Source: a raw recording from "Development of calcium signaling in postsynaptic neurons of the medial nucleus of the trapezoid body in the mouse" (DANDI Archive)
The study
The medial nucleus of the trapezoid body (MNTB) is an auditory brainstem relay of glycinergic neurons, each driven by a giant glutamatergic synapse, the calyx of Held. The authors image calcium in MNTB neurons in brainstem slices from mice aged one day to three weeks, spanning hearing onset (about day 12), while giving transmitter receptor agonists or trains of electrical stimuli.

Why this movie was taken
It is one of many recordings made to compare receptor-driven calcium signals across ages. Here AMPA, an agonist of AMPA-type glutamate receptors, is applied to a slice from a female mouse at postnatal day 21. Widefield GCaMP fluorescence brightens as calcium rises. Left: fluorescence at fixed contrast, not bleach-corrected. Right: dF/F against the first 40 s, roughly bleach-corrected, from -6.0% (black) to +18.1% (white); dark grey is no change. Paired light and dark edges there suggest tissue movement, slowly darkening cells may be bleaching, and bands or uniform shifts may be optical. Motion is not corrected. 100 frames, about 6 s apart, 0 to 594.8 s (every second raw frame, 4x4 binned). Drug times, dose and spatial scale are not recorded; orientation may be rotated or mirrored. The recording was not selected for its content and may be uneventful.

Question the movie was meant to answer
Does fluorescence in MNTB cells change during a recording with AMPA application at this age, and if so when, where and how much?

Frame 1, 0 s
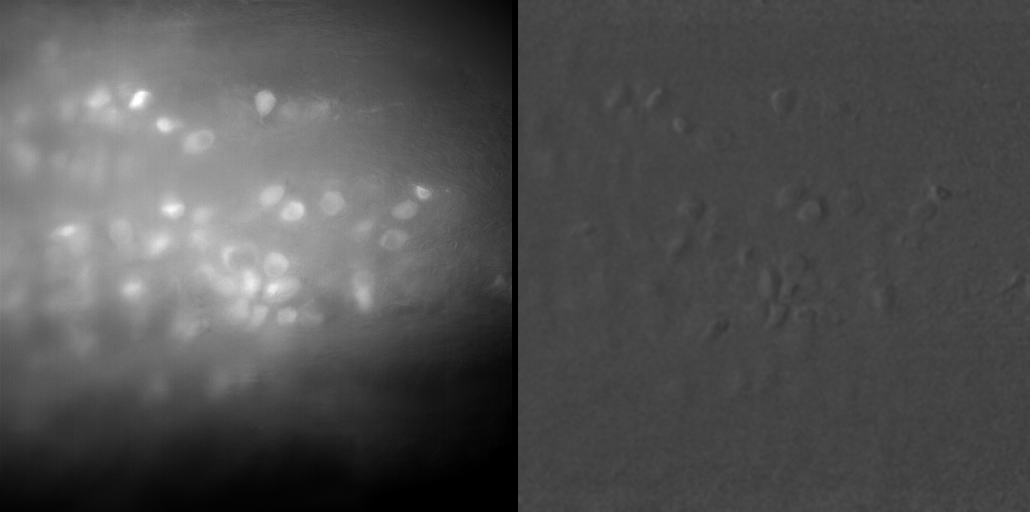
The neurons in this slice are in a quiet baseline state, with no cell-wide calcium rise. MNTB principal neurons have compact, rounded bodies, each normally wrapped by a calyx of Held whose glutamate opens AMPA receptors and drives precisely timed spikes; they in turn release glycine onto other auditory nuclei. The calyces are not visible here. The GCaMP-expressing somata lie scattered and clustered through the tissue, some sharp and others blurred because they sit deeper. A few show a dimmer centre, consistent with sensor kept out of the nucleus. The very bright, filled cells could hold more sensor, more calcium or be unhealthy, so resting brightness alone does not rank their calcium.

AMPA added to the slice should bypass the calyx and reach receptors on many cells. Calcium could enter through AMPA receptors lacking GluA2 and through voltage-gated channels opened by depolarization. By three weeks, known from other work, strong potassium currents and calcium-binding proteins restrain firing and calcium swings in these neurons, so the response may be smaller or briefer than in a neonate.

The dF/F signal is nearly flat, with only paired light and dark rims around somata, which fit slight tissue shift rather than calcium change.

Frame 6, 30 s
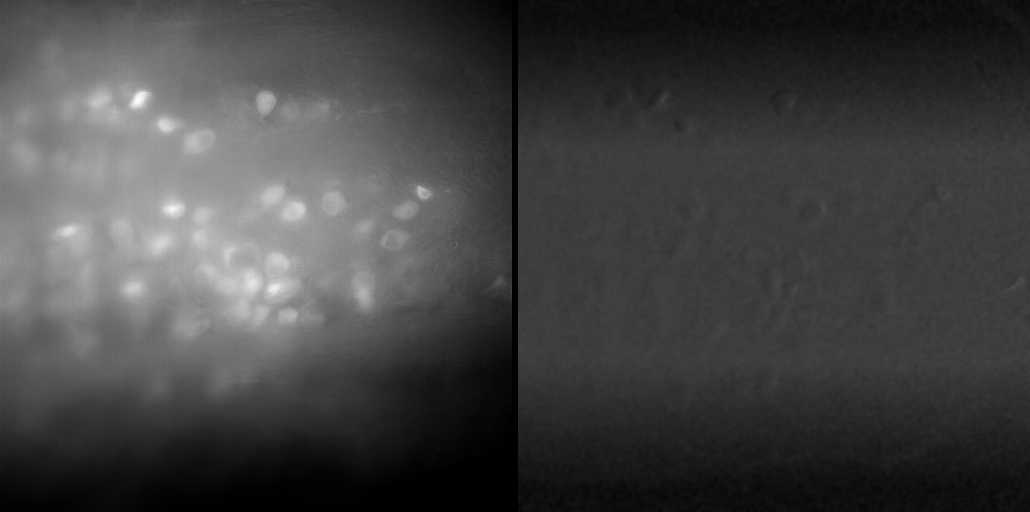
The MNTB neurons stay at rest through the first half minute, and no soma shows a calcium rise of its own. That fits a slice in which the calyx axons are cut off from the cochlea, leaving little to drive the principal cells. Occasional single spikes could still occur, because each admits little calcium, mature neurons probably buffer and clear it quickly, and sampling every 6 s would miss brief transients. Either AMPA has not yet reached these cells, or it has not raised their calcium detectably.

The rims around somata fade by about 18 s and return faintly by 30 s, as expected if the tissue is drifting slowly past its average baseline position. The darkening at 30 s crosses cells and cell-free tissue alike in straight-edged bands, so it is an optical change rather than a fall in calcium. Because this interval also defines the baseline, it mainly sets the noise level against which a later response must stand out.

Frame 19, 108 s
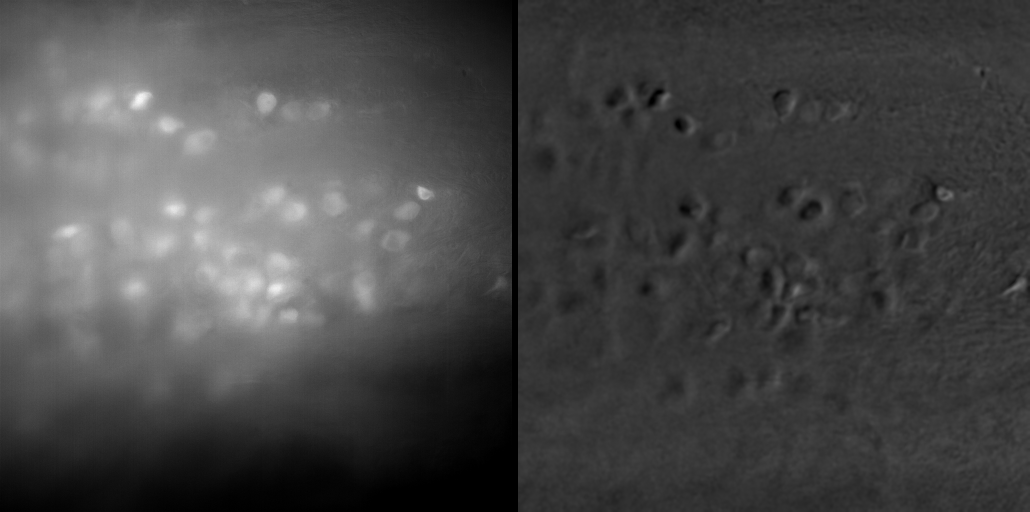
The MNTB neurons still show no calcium rise that stands apart from movement, so there is no sign through 108 s of a shared AMPA response. If the drug had depolarized these cells strongly, many somata should brighten throughout within a few frames. Instead, paired dark and light edges deepen, with the dark side the same on most cells, as expected if the whole slice keeps sliding one way, as it has since the first frames.

Several in-focus somata now look softer, and some blurred, deeper cells darken as a whole. The slice is probably also shifting in depth, with bleaching contributing; a true fall in calcium is possible but less likely to progress this gradually in scattered cells. The small bright cell at the nucleus's sparse end and the process beyond it gain light edges, but both could simply be moving or coming into focus. Slow swelling of the tissue could cause such drift, though perfusion or mechanical settling would too. The optical bands over the cell-poor flanks clear at 54 s, return at 60 to 66 s and clear again by 72 s, without any accompanying change in the cells.

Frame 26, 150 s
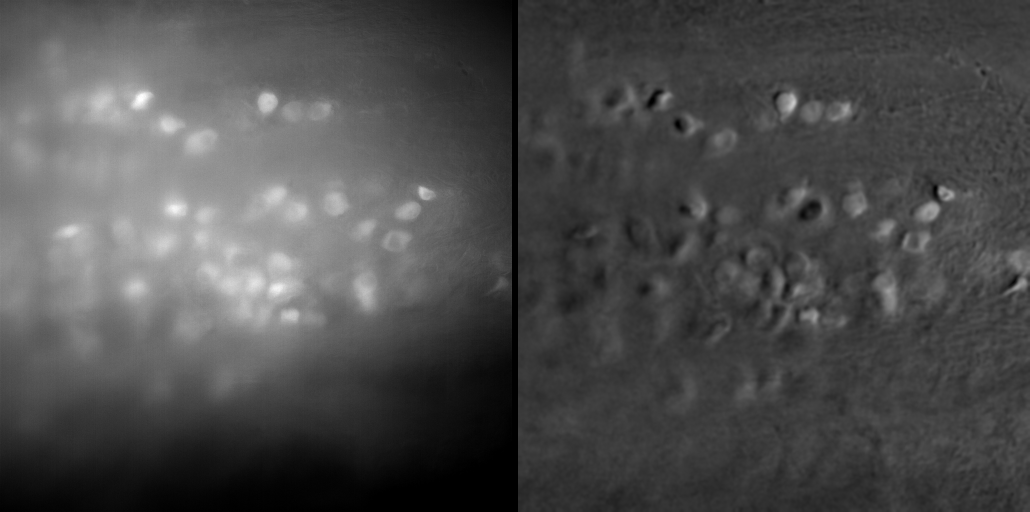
The first likely AMPA response begins at 150 s: MNTB neurons toward the sparse end of the nucleus raise their calcium together. Their somata brighten throughout within one 6 s step, most by about 4 to 8%, including the row of three along one border, several cells near the small bright cell, and an elongated soma that had been dark at 144 s. Movement explains this poorly, because the slice hardly shifts over this step while cell interiors brighten; at 114 s a jolt produced paired edges without any cell-wide rise, and most of it had sprung back by 120 s, leaving the slice slightly further along its sideways drift.

AMPA is probably depolarizing these neurons and opening voltage-gated calcium channels, with some entry through the receptors themselves, since AMPA receptors at this synapse let calcium through (PMC6961283). The tissue between somata lifts too, by about 2% at the sparse end and under 1% at the opposite end, where many cells remain dark or rimmed. The drug may therefore be arriving from the sparse side, although depth, receptor number and buffering could also differ. One soma among responders gains nothing on its surroundings, perhaps unresponsive or masked by focus loss. With only one frame, persistence and spread remain untested.

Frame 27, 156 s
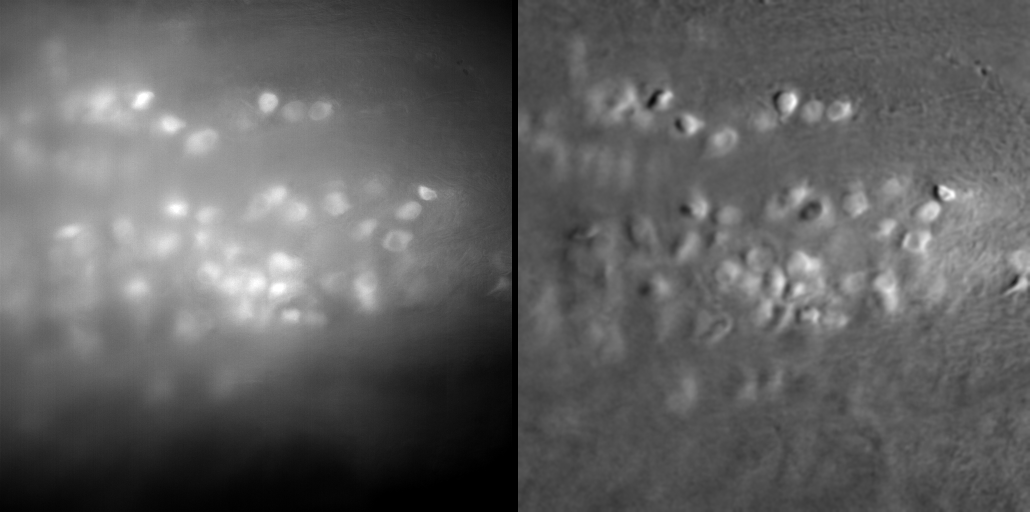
The calcium rise now sweeps through the MNTB population, which strengthens the case for an AMPA response. In one 6 s step the signal across the nucleus climbs from about 0.5% to 5%. The first responders near the sparse end brighten further, and more neurons join them: a faint soma beside the row of three, a blurred cell near the small bright one, and several somata in the dense cluster, where one at the upper edge brightens across most of its body. Blurred cells in the opposite border group also brighten. The far opposite end lags, at roughly half the rise seen near the sparse end, which fits AMPA arriving from the sparse side, though depth and sensitivity could also stagger onset.

The tissue between somata brightens as well, most beyond the sparse end. Out-of-focus neurons, dendrites and fine processes carrying sensor are probably loading with calcium, and widefield light scattered from them would reach cell-poor areas too. A shared optical shift may add a little. The dark soma among the responders lightens only about as its surroundings do, so its own response is at most small or hidden by blur.

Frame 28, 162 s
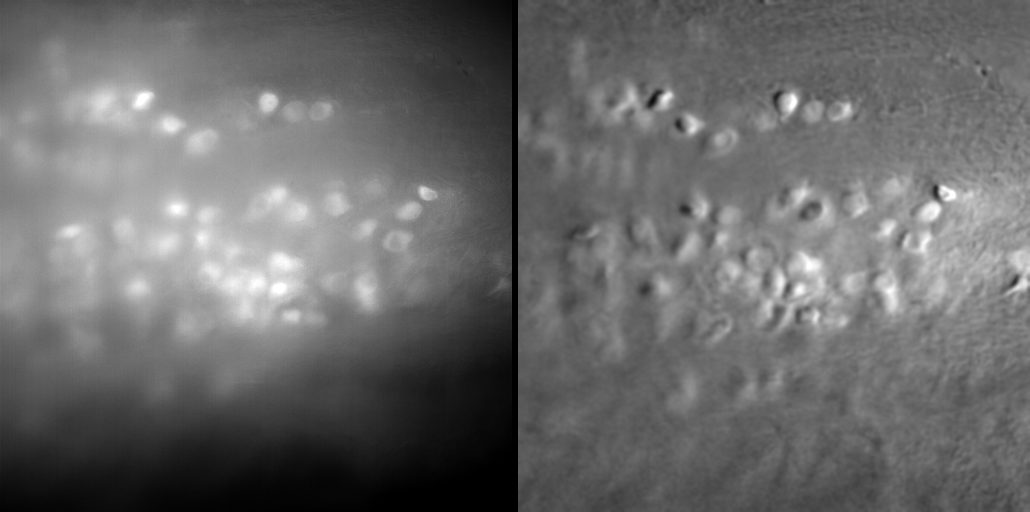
The MNTB neurons' calcium rise is still building about 12 s after it began, though more slowly. Signal across the nucleus climbs from about 5 to 7%, and the cells near the small bright one gain a further 2 to 3%. The first responders no longer pull away from their surroundings, because the tissue around them rises about as fast as they do; the rounded soma between the dark soma and the small bright cell even stands out less. Early cells may be nearing a balance between calcium entry and removal while deeper neurons and fine processes, reached later by the drug, continue to load.

Scattered light from those unseen cells would lift every somatic value, so each cell's own rise is smaller than its total brightening. The gradient remains highest at the sparse end and lowest at the opposite end, in keeping with a response that spreads across the nucleus. Blurred cells in the opposite border group add little more, as focus there is also shifting. The dark soma still shows no rise of its own.

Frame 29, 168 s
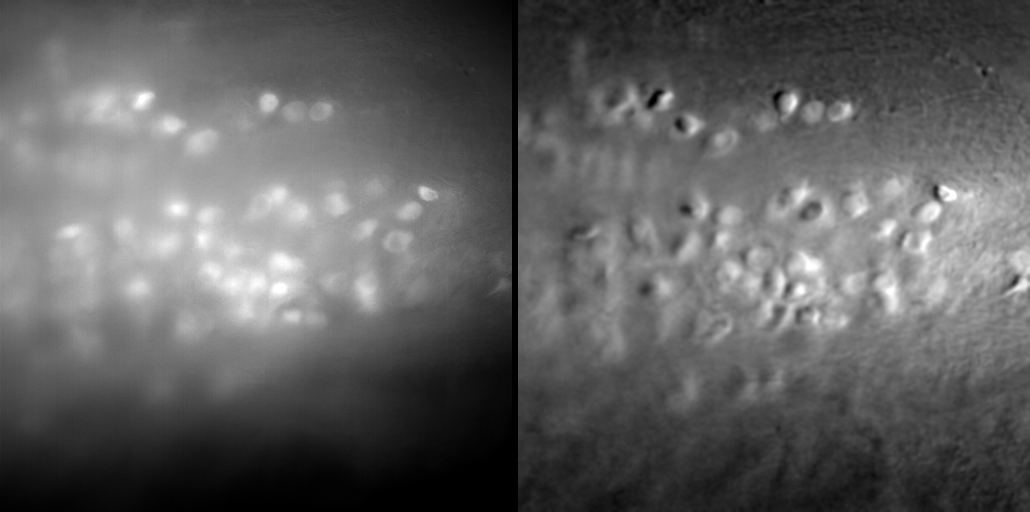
The MNTB neurons hold their raised calcium and gain slightly, with signal across the nucleus at about 8%, 18 s after onset. The row of three and the cells near the small bright one stand out from their surroundings about as much as at 162 s, and the dark soma still shows no response of its own. The opposite end, which lagged from the start, edges upward too.

A separate event crosses the picture: tissue on both flanks, largely empty of labelled cells, darkens by about 4 to 5% within one 6 s step. Calcium does not fall that way, and the same straight-edged darkening came at 30 to 66 s, before any cell responded. A change in illumination or in the fluid above the slice is more likely. Because those earlier episodes hardly altered the nuclear band, this one does not explain the brightening of the nucleus since 150 s, which fits calcium in neurons and their processes better.

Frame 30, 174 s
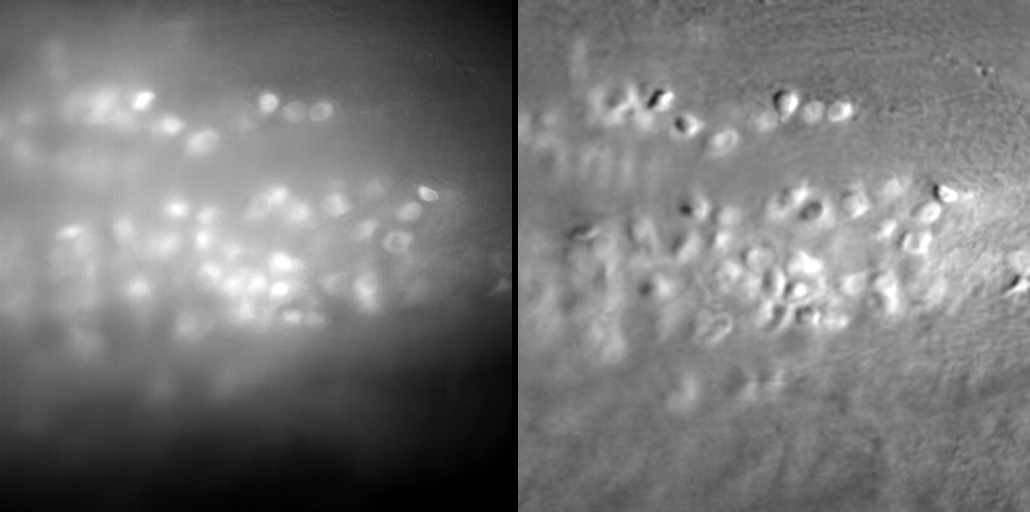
The MNTB response takes another step up about 24 s after onset. The early responders near the sparse end reach about 14 to 16% above baseline, close to the most they have shown, and signal across the nucleus climbs to about 10%. The largest gain is now at the opposite end, from about 5 to 7%, where blurred cells and the tissue between them are filling in behind the sparse end. This order fits AMPA spreading across the nucleus, or reaching deeper cells later, and opening calcium entry as it goes.

Both flanks recover within this step, confirming that their darkening at 168 s was a brief optical change. Some of the shared lift could come with that recovery, but the gain at the opposite end exceeds the one at the sparse end. Individual somata there gain little on their surroundings, so most of the added light probably comes from out-of-focus neurons and processes. The dark soma still shows no response of its own.

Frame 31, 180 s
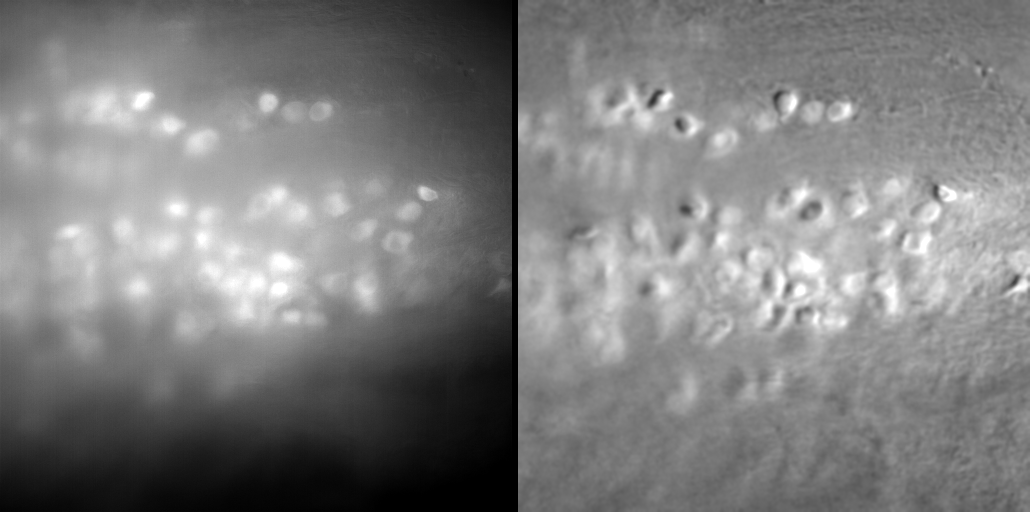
The MNTB response is at about its height near the sparse end and centre of the nucleus, 30 s after onset, while the opposite end is still climbing. Signal is about 11% in the centre and steady near the sparse end, but rises from about 7 to 9% at the opposite end, where blurred cells and the tissue between them lighten together. The early cells now begin to lose contrast against their surroundings, as expected if they are reaching their limit while later or deeper neurons catch up, although fading focus also lowers their contrast. Calcium entry through AMPA receptors and voltage-gated channels is probably near balance with extrusion in the early cells.

Because few somata at the opposite end are in focus, recruitment there is read from pooled light rather than from single cells; scattered light and deep fine processes contribute. An optical shift alone would not be expected to lift one end and leave the other flat.

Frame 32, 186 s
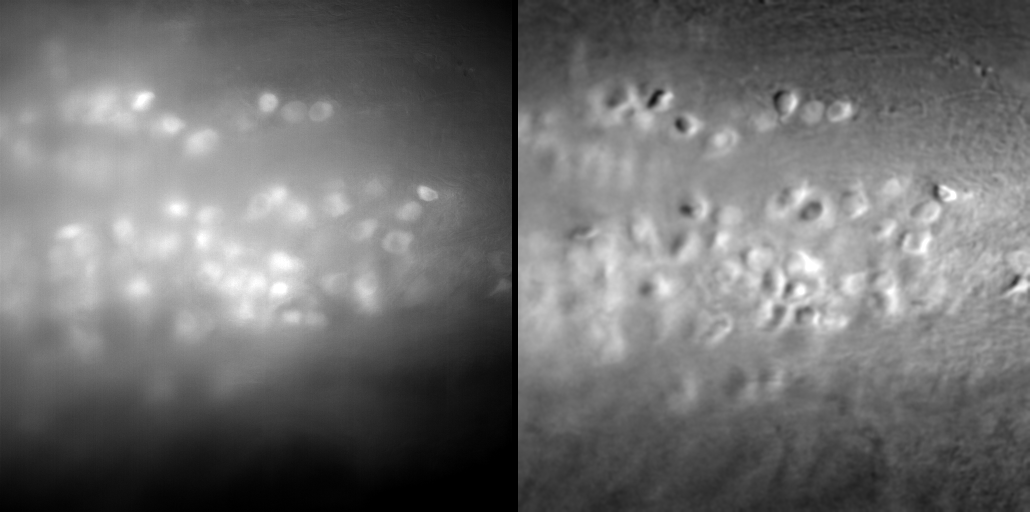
The two ends of the MNTB now differ: neurons near the sparse end start to lose calcium signal about 36 s after onset, while the opposite end holds and edges higher. The cells near the small bright one fall by about 2%, partly through lost contrast against tissue that dims less, so extrusion, receptor desensitization or falling AMPA may be starting to outpace entry there; focus loss could add to it. The opposite end stays near 9.5%, as expected if its response began later. The dark soma still shows no response.

Both sparsely labelled flanks darken together within this step while the nuclear band stays light, as at 168 s. Calcium loading in dendrites cannot dim tissue on both sides, so the illumination or the fluid above the slice has probably shifted again. The dimming of the row of three, which lies toward one flank, is therefore partly optical.

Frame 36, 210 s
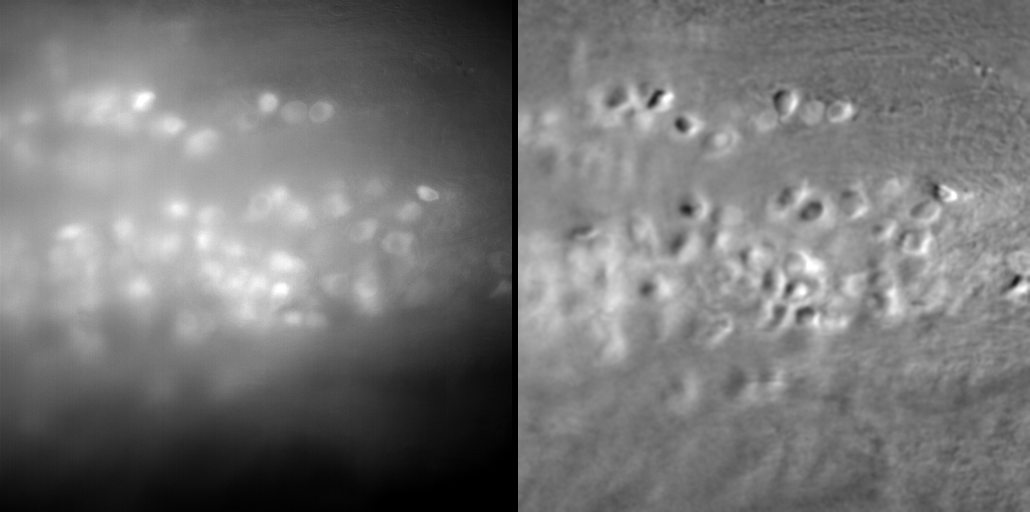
The MNTB response passes its peak across the whole nucleus. The opposite end tops out at about 10.7% at 204 s, some 24 to 30 s after the sparse end, and by 210 s both ends are falling. AMPA washout, receptor desensitization or extrusion outpacing entry could each explain the decline, though the drug timing is unknown. The staggered peak repeats the staggered onset, as expected of a stimulus that crosses the tissue or penetrates to deeper cells with a delay.

Near the sparse end the fall is further along: somata near the small bright cell have interiors only a little above their surroundings by 210 s, leaving mostly light rims, and the middle and faint cells around the row of three are dimmer too. Part of that lost contrast is blurring, because the slice keeps slipping in focus. The flanks recover by 192 s, confirming another brief optical change. The dark soma shows no response of its own.

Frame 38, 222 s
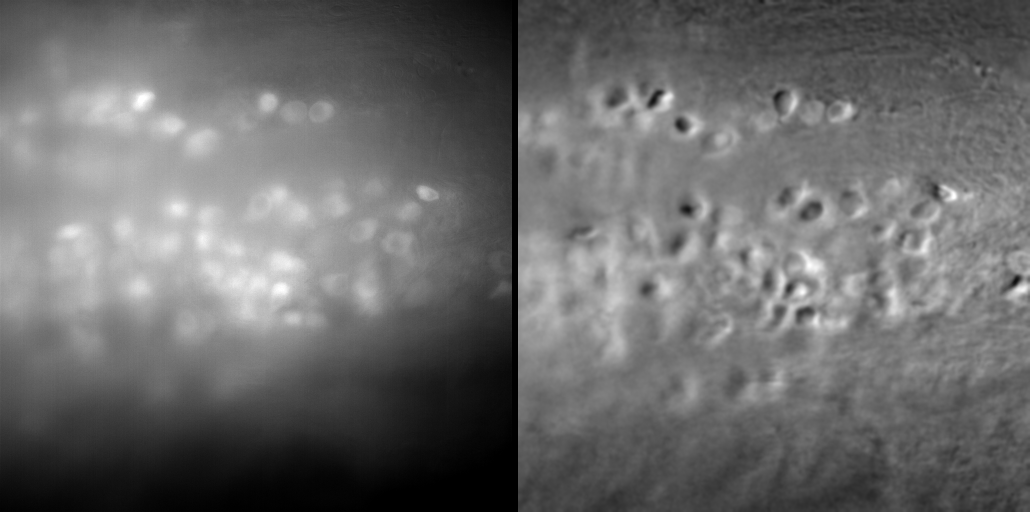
The MNTB neurons continue to lose their raised calcium signal over these 12 s. Pooled signal across the nucleus falls from about 8.5 to 7.3%, at both ends alike, so extrusion now outpaces entry throughout the population. The middle cell of the row of three and the faint soma beside it stay above their surroundings, while cells near the small bright one keep mostly light rims; there, blurring has removed most of the contrast of single cells. The dark soma still shows no response.

Between 216 and 222 s both sparsely labelled flanks darken together while the nuclear band barely changes, as at 168 and 186 s. This further episode supports a recurring bath or illumination disturbance, and tissue with few labelled cells is unlikely to lose calcium this way. A cell at the far edge of the sparse end gains a light rim, but the dark and light edges just beside it make movement as likely as a late AMPA response.

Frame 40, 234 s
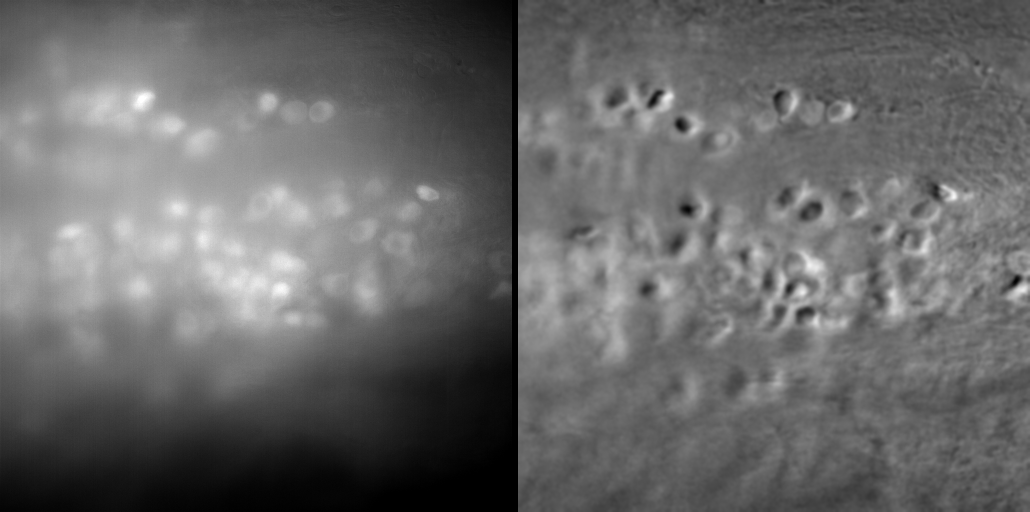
The MNTB neurons keep clearing calcium, and no new response appears over these 12 s. Pooled signal across the nucleus slips from about 7.3 to 6.0%, a little over half its peak, about 84 s after onset. Decay over minutes is far slower than GCaMP itself, so AMPA is probably still present at a falling level, or these mature neurons clear a large load slowly. The middle cell of the row of three and the faint soma beside it still stand above their surroundings, while cells near the small bright one remain mostly rimmed. The dark soma still shows no response.

The flanks return toward baseline by 234 s while the nucleus dims. Opposite changes in the two regions mean that the flank disturbance does not cause the nuclear fall, though bleaching and focus loss may add to it.

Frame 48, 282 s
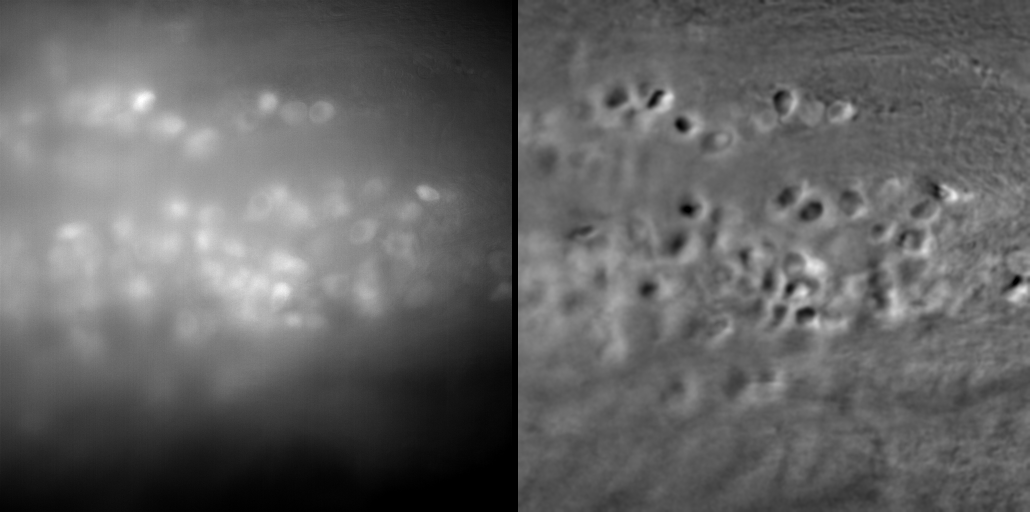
The MNTB neurons show no new calcium response over these 48 s, and the slow decline of the first one continues. Pooled signal across the nucleus goes from about 6 to 4.8%, less than half its peak, interrupted by a lift of about 1% at 264 s that both ends and both flanks share and that is therefore probably optical. Calcium entry is still only slowly losing to extrusion, perhaps because AMPA washes out of the slice gradually. The middle cell of the row of three and the faint soma beside it dim with the tissue but still stand slightly above it. The dark soma remains unresponsive.

At 240 s the paired edges sharpen across many cells and relax by 246 s, so the slice jolted briefly without any soma brightening throughout. Both sparsely labelled flanks then darken at 252 s and largely recover by 258 s, the fourth such optical disturbance since the response began. None of these episodes reproduces the cell-wide brightening of 150 s.

